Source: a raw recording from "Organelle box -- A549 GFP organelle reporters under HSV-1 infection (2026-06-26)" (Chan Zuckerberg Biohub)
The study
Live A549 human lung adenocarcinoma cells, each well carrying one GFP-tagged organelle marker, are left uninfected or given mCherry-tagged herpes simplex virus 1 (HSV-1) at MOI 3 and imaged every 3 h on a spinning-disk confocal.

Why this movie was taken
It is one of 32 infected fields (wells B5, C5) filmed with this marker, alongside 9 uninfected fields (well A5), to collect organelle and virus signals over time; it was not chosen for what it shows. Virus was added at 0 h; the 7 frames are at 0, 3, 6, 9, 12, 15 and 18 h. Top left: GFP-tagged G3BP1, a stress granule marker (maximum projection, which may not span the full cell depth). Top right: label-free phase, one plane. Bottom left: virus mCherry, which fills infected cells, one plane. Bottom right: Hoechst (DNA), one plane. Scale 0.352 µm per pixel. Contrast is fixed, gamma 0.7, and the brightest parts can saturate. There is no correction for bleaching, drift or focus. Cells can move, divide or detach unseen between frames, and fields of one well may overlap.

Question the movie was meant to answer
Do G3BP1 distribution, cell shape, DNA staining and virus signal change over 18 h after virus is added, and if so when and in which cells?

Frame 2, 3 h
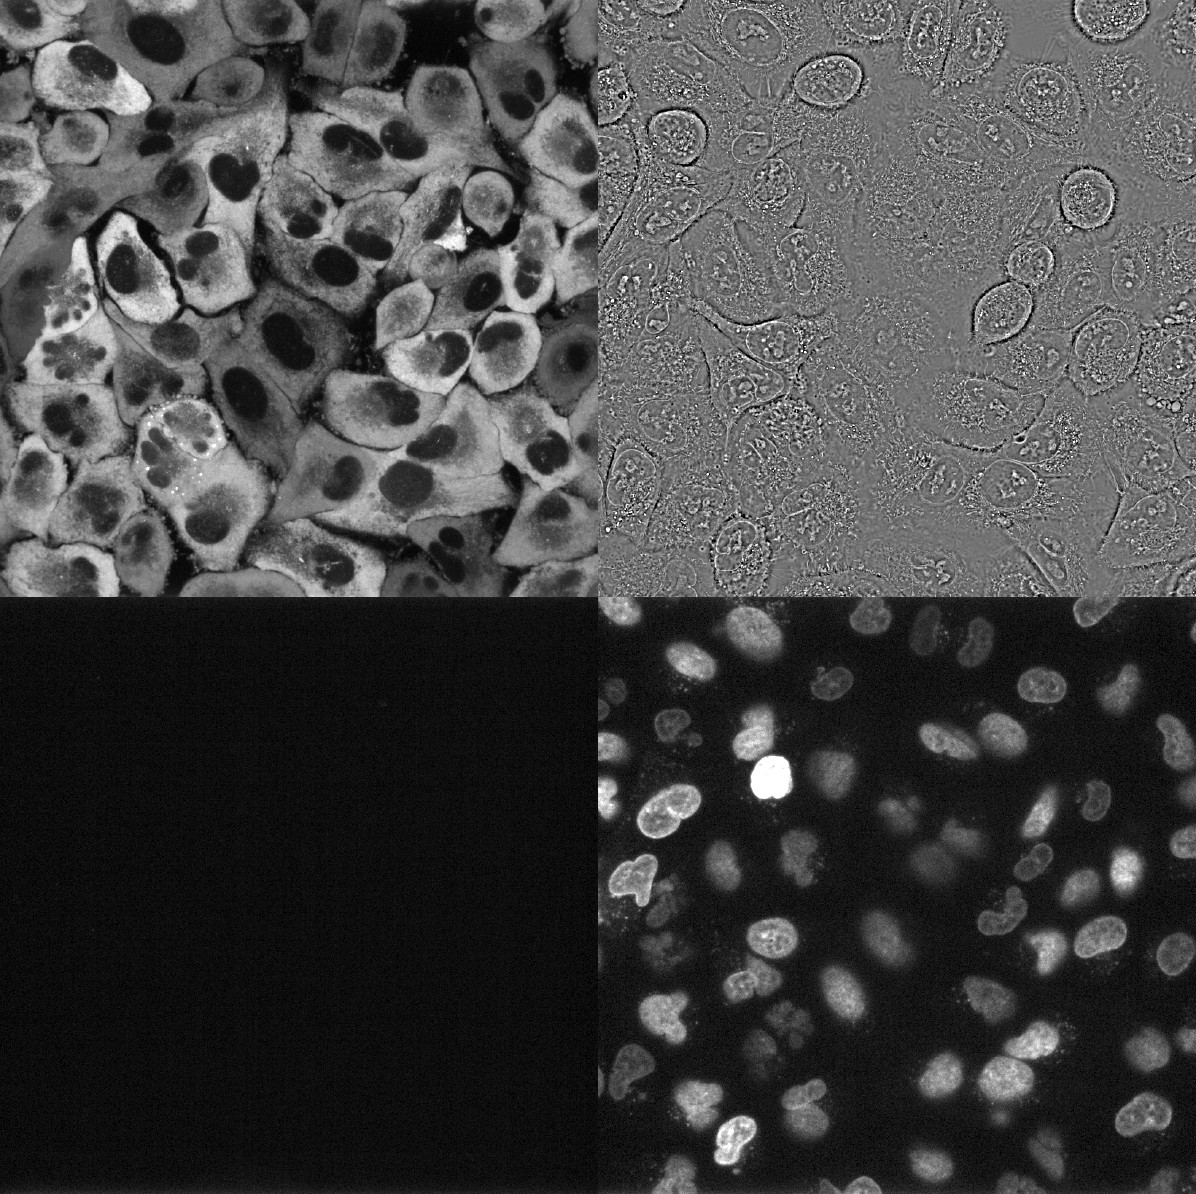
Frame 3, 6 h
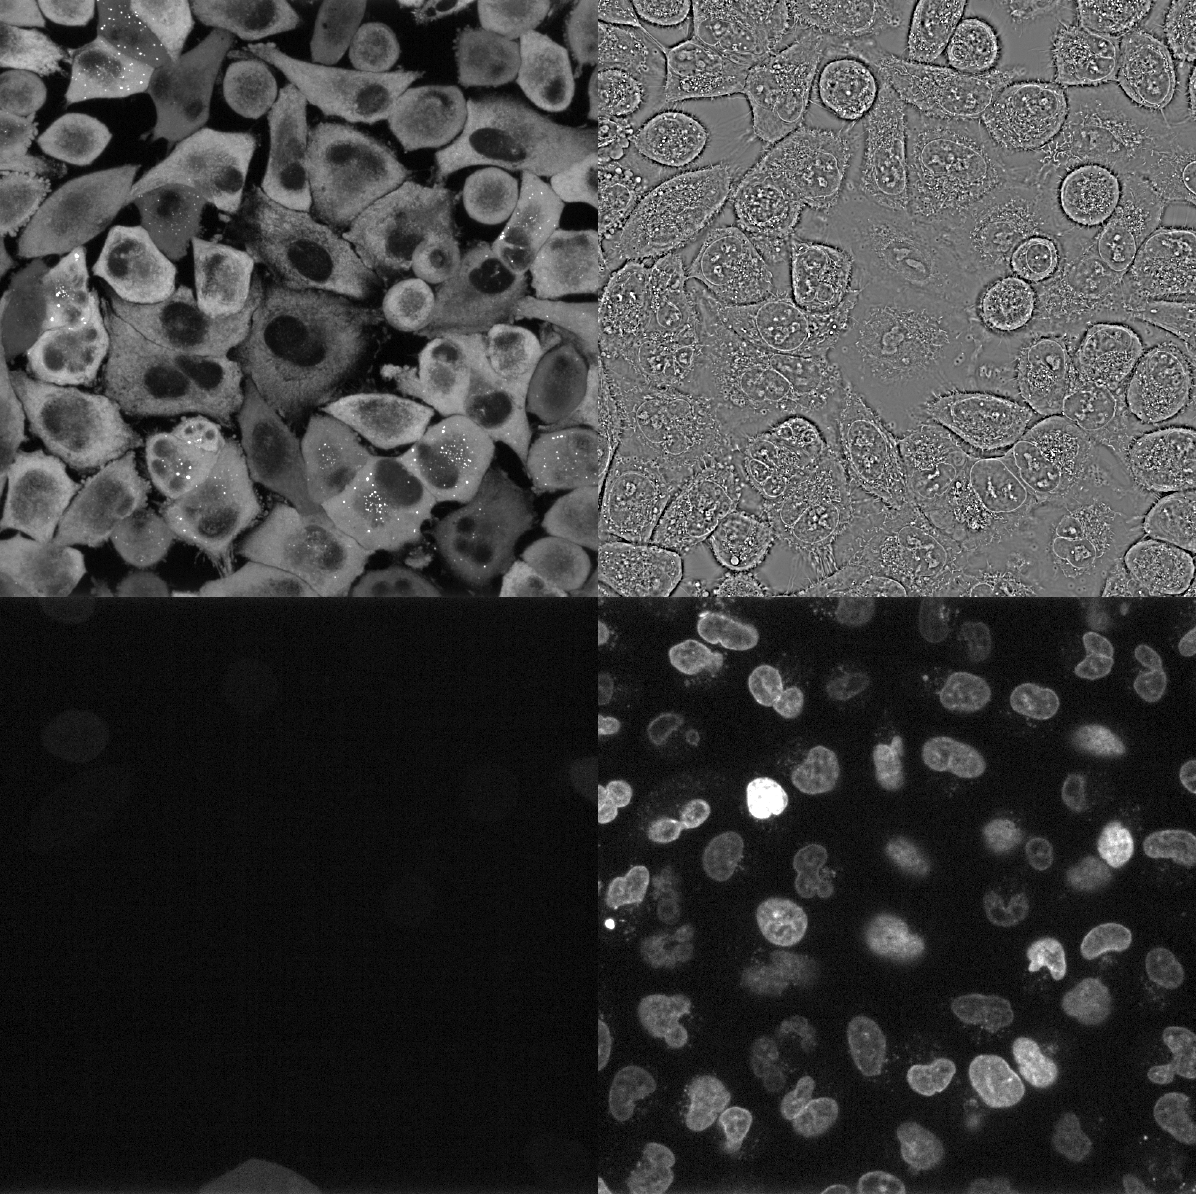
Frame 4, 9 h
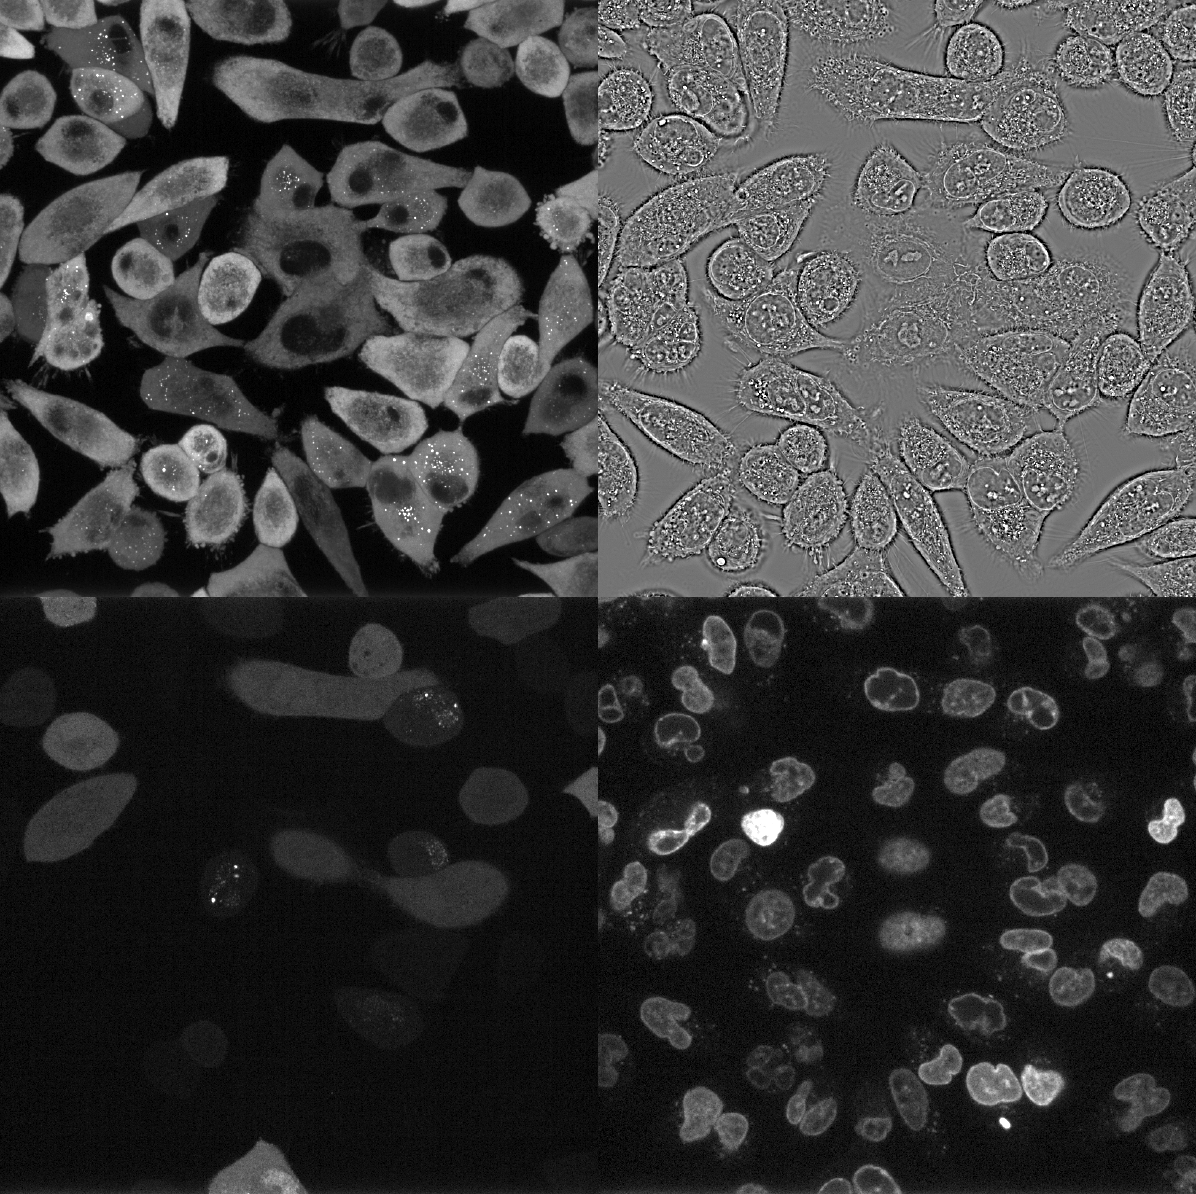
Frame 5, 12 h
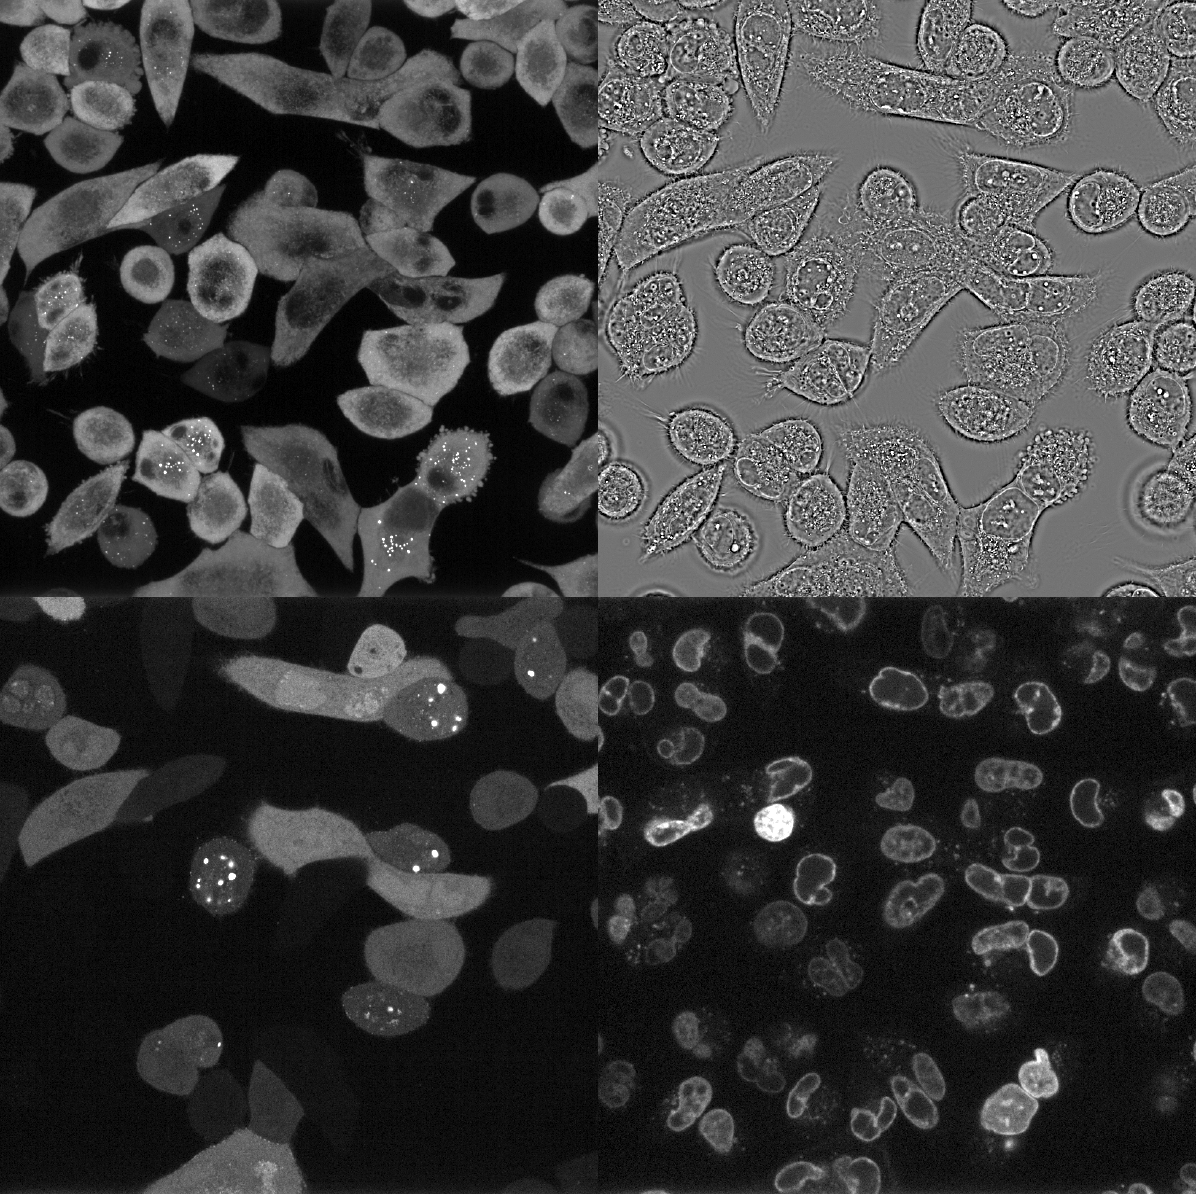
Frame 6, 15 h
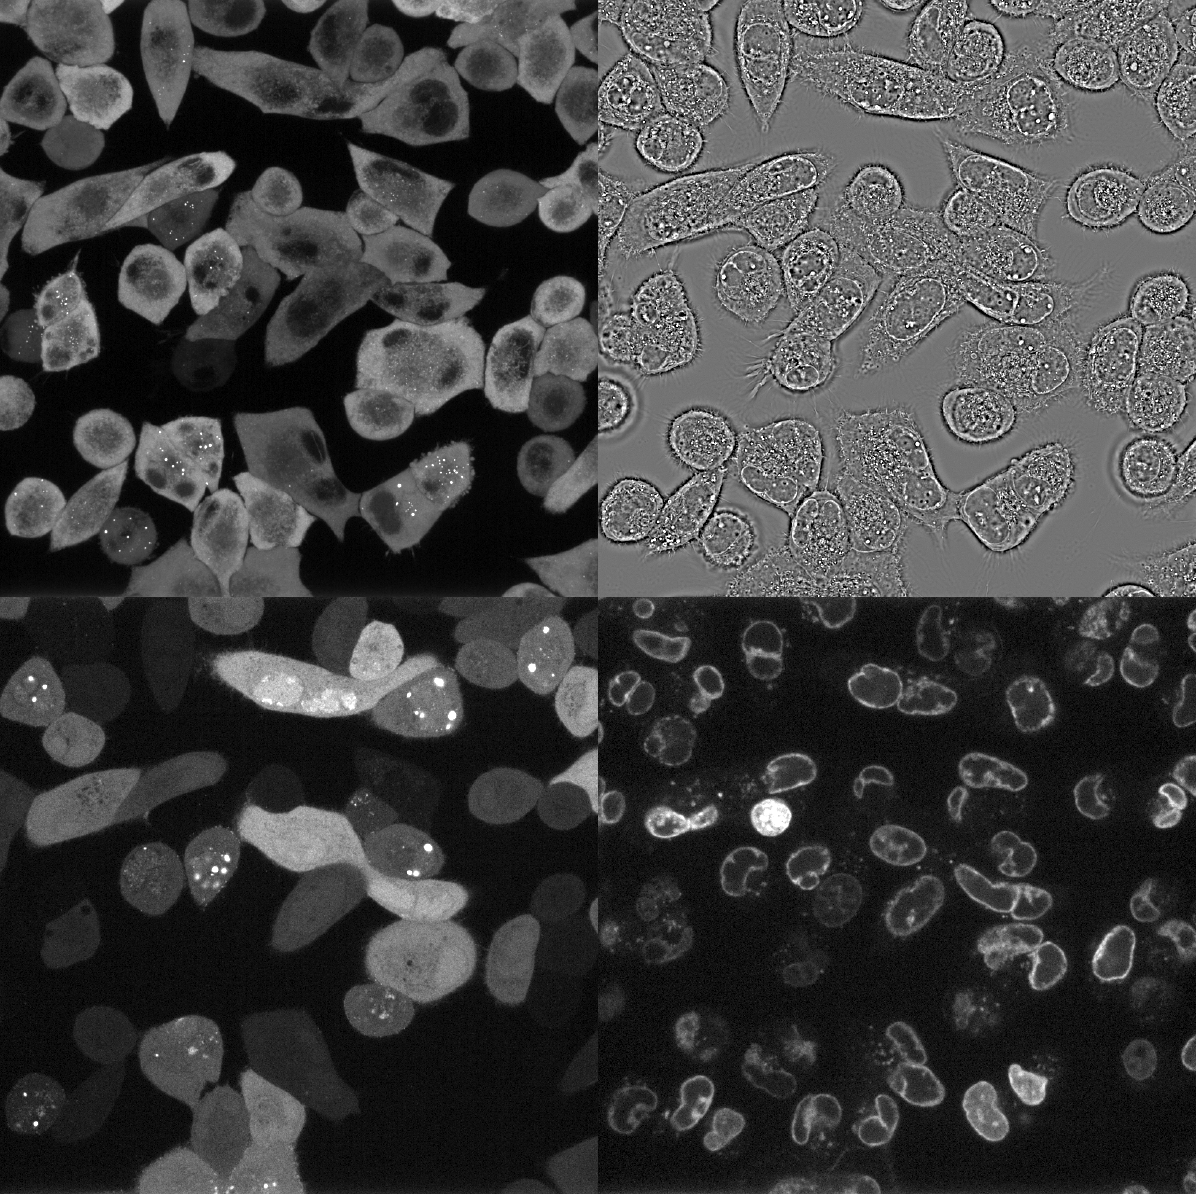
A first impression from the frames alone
G3BP1 condenses about 6 h before detectable mCherry, and granules grow while virus expression rises. Seen: spots appear at 3 h, mCherry is first detectable at 9 h, clusters are densest at 12 h as mCherry rises, and scattered spots remain at 18 h. Most strong expressers are smooth. Known: wild-type HSV-1 is not usually seen to accumulate stress granules (PMC4810271), because vhs, ICP34.5 and Us11 counter PKR. Inference: these cells condensed G3BP1 early in a slow infection that made suppressors late or too little, or they were stressed already and infection was delayed. The order of events is firm; the identity of the spots as canonical stress granules is not.

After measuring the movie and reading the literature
Stress-protein specks appear before the virus signal
In lung cells given herpes simplex virus, clusters of specks of the stress-granule protein G3BP1 lay mostly in cells without visible virus signal at 9 to 12 hours (36 of 42 clusters, four fields), but by 18 hours most clusters (14 of 19) lay in cells that had some.

G3BP1 is spread through the cytoplasm of unstressed cells and gathers into granules when translation stalls or foreign RNA is sensed. HSV-1 is usually described as preventing this.

What cannot be settled here comes first: no stain shows which cells are infected, and neither the identity of the spots nor any pathway was tested.

The two touching cells show the reported order by eye: G3BP1 spots from 3 h, mCherry at background through 6 h, 18 against 13 at 9 h, and 81 at 18 h with spots still present. The 3 h onset is softer than claimed. It rests on a box count (13 spots against 2), the stricter cluster rule first calls the pair at 12 h, and the field as a whole has fewer spots at 3 h than at 0 h (31 against 43). Growth alongside virus expression is not confirmed: amplitude rises between 3 and 6 h, then is flat, with saturation.

The pair is one example of a wider response. Clusters occur in 4 of 4 infected fields (two wells), against one group in 14 frames of two uninfected fields (one well). At 9-12 h, 36 of 42 groups are in mCherry-dark cells; at 12 h, 78 of 95 spots lie on the 24% of cell area that is dark. Later this reverses in absolute numbers: at 18 h, 14 of 19 groups are mCherry-positive, although dark area is still over-represented. Of 7 spotted main-field cells followed by eye, 5 are dark or nearly dark at 18 h; 2 turned red, one after losing its spots and one keeping them. Condensation commonly precedes the visible reporter but does not bar it.

The proposed slow infection fails for this pair: its mCherry is at the 58th to 67th percentile of the field from 9 to 18 h. For dark spotted cells, early, slow or abortive infection is my preferred inference (0.6); stressed bystanders remain possible. 'Before mCherry' is not 'before viral genes'.

The spots may not be canonical stress granules: in A549, RNase L makes small round G3BP1 bodies. TIA1 staining, RNase L knockout and emetine would help separate them.

No paper accompanies the data. The nearest opened paper shows replicating HSV-1 inducing GFP-G3BP1 granules in HT1080 cells at 24-36 h through STING and PERK. What is left is earlier onset in A549 and the order relative to a reporter; two vhs papers were closed. The maximum projection and single-plane mCherry could misassign spots or timing, but identically processed control fields make them an unlikely source of the clusters.

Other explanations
1. Identity: RNase L-dependent bodies, not canonical stress granules. For: in A549, dsRNA gives small round G3BP1 bodies; the two spots profiled here are 2-3 pixels, about 1 µm or less. Against: size is not diagnostic, the profiles are saturated, and nothing else was tested. About 0.35; stress granules, canonical or reduced by vhs, about 0.45; other 0.2.
2. Bystander stress in uninfected cells (interferon, dying neighbours, inoculum). For: 5 of 7 followed cells dark or nearly dark to 18 h. Against: others later turn red. About 0.25.
3. Handling, plating density or well effect. For: one control well only, sparser at the start, mock inoculum not stated; one infected field has a group at 0 h. Against: near-zero groups in control under the same imaging. About 0.1.
4. Rounding and thickness in the projection making texture look like spots. For: no shape-matched control was measured. Against: spots are compact and present in flat cells, and rounded control cells look smooth by eye. About 0.05.
5. Reporter latency: viral genes may be on before mCherry is visible. Not excluded; about 0.5 that viral expression preceded the spots.
6. Red bleed-through: spots occur where mCherry is absent. Below 0.01.

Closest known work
Nearest, opened: PMC13431489 (passages). HSV-1 KOS at MOI 1 raises the fraction of HT1080 GFP-G3BP1 cells with stress granules at 24 and 36 h; UV-inactivated virus gives none; PERK inhibition or STING loss reduces them; granule-bearing cells have low translation. Same: GFP-G3BP1 puncta after HSV-1 in a fraction of cells. Differs: cell line, later times, and no per-cell viral reporter in the passages I read. What is left as new: spots from 3-6 h in A549, and their ordering relative to a viral reporter.
PMC4810271 (opened): review saying stress-granule accumulation is not observed with HSV-1 F and KOS; the first reader cited it correctly, but PMC13431489 reports otherwise.
PMC7008361 (opened): RNase L-dependent G3BP1 bodies in A549 after dsRNA; same cells and similar look; no HSV in the passages returned.
PMC6570482 (opened): single-cell HSV-1 in fibroblasts; antiviral response in rare abortive cells; no G3BP1 in the passages returned.
PMC6070287 (opened in part): early profound shutoff then recovery during HSV spread; no G3BP1 imaging in the passages returned.
PMC12011305 (opened): HSV-1 and PKR with ADAR1 loss, including A549; pathway context.
PMC13426940 (abstract only): adenovirus mutants form stress granules or RLB-like granules.
PMC6052315 (Burgess and Mohr) and PMC4907241 (Dauber), on vhs and stress granules: not in the open collection, so not checked; likeliest to hold a closer match.

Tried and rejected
Withdrawn from my first draft after recounting: that most condensate-bearing cells express late or not at all, that the pair is a rare exception, and that strong expressers keeping spots are uncommon; the 15-18 h counts (10 and 14 of 19 groups mCherry-positive) go against these.
First spot detector picked up edges and texture and did not separate infected from control; replaced by a ring-contrast detector that finds obvious granule cells. The replacement undercounts crowded spots and misses the pair as a cluster before 12 h.
Rejected: slow infection of the pair by reporter timing; red bleed-through; growth during mCherry rise; a count peak at 12 h. Multilobed nuclei as sole cause is disfavoured by eye (seen in controls without clusters), but no matched rate was counted.
Not done, and no calls remain: cell segmentation, tracking in all fields, a shape-matched control, a field-overlap test. 
Raw-data handling: GFP is a maximum projection and mCherry one plane, so a spot above or below can be assigned to the wrong overlapping cell and weak out-of-plane mCherry can be missed. The grey levels are 8-bit, gamma-coded and clipped; my mCherry values are median-filtered. This could shift timing or cell assignment, but does not readily produce clusters only in infected wells under identical processing.

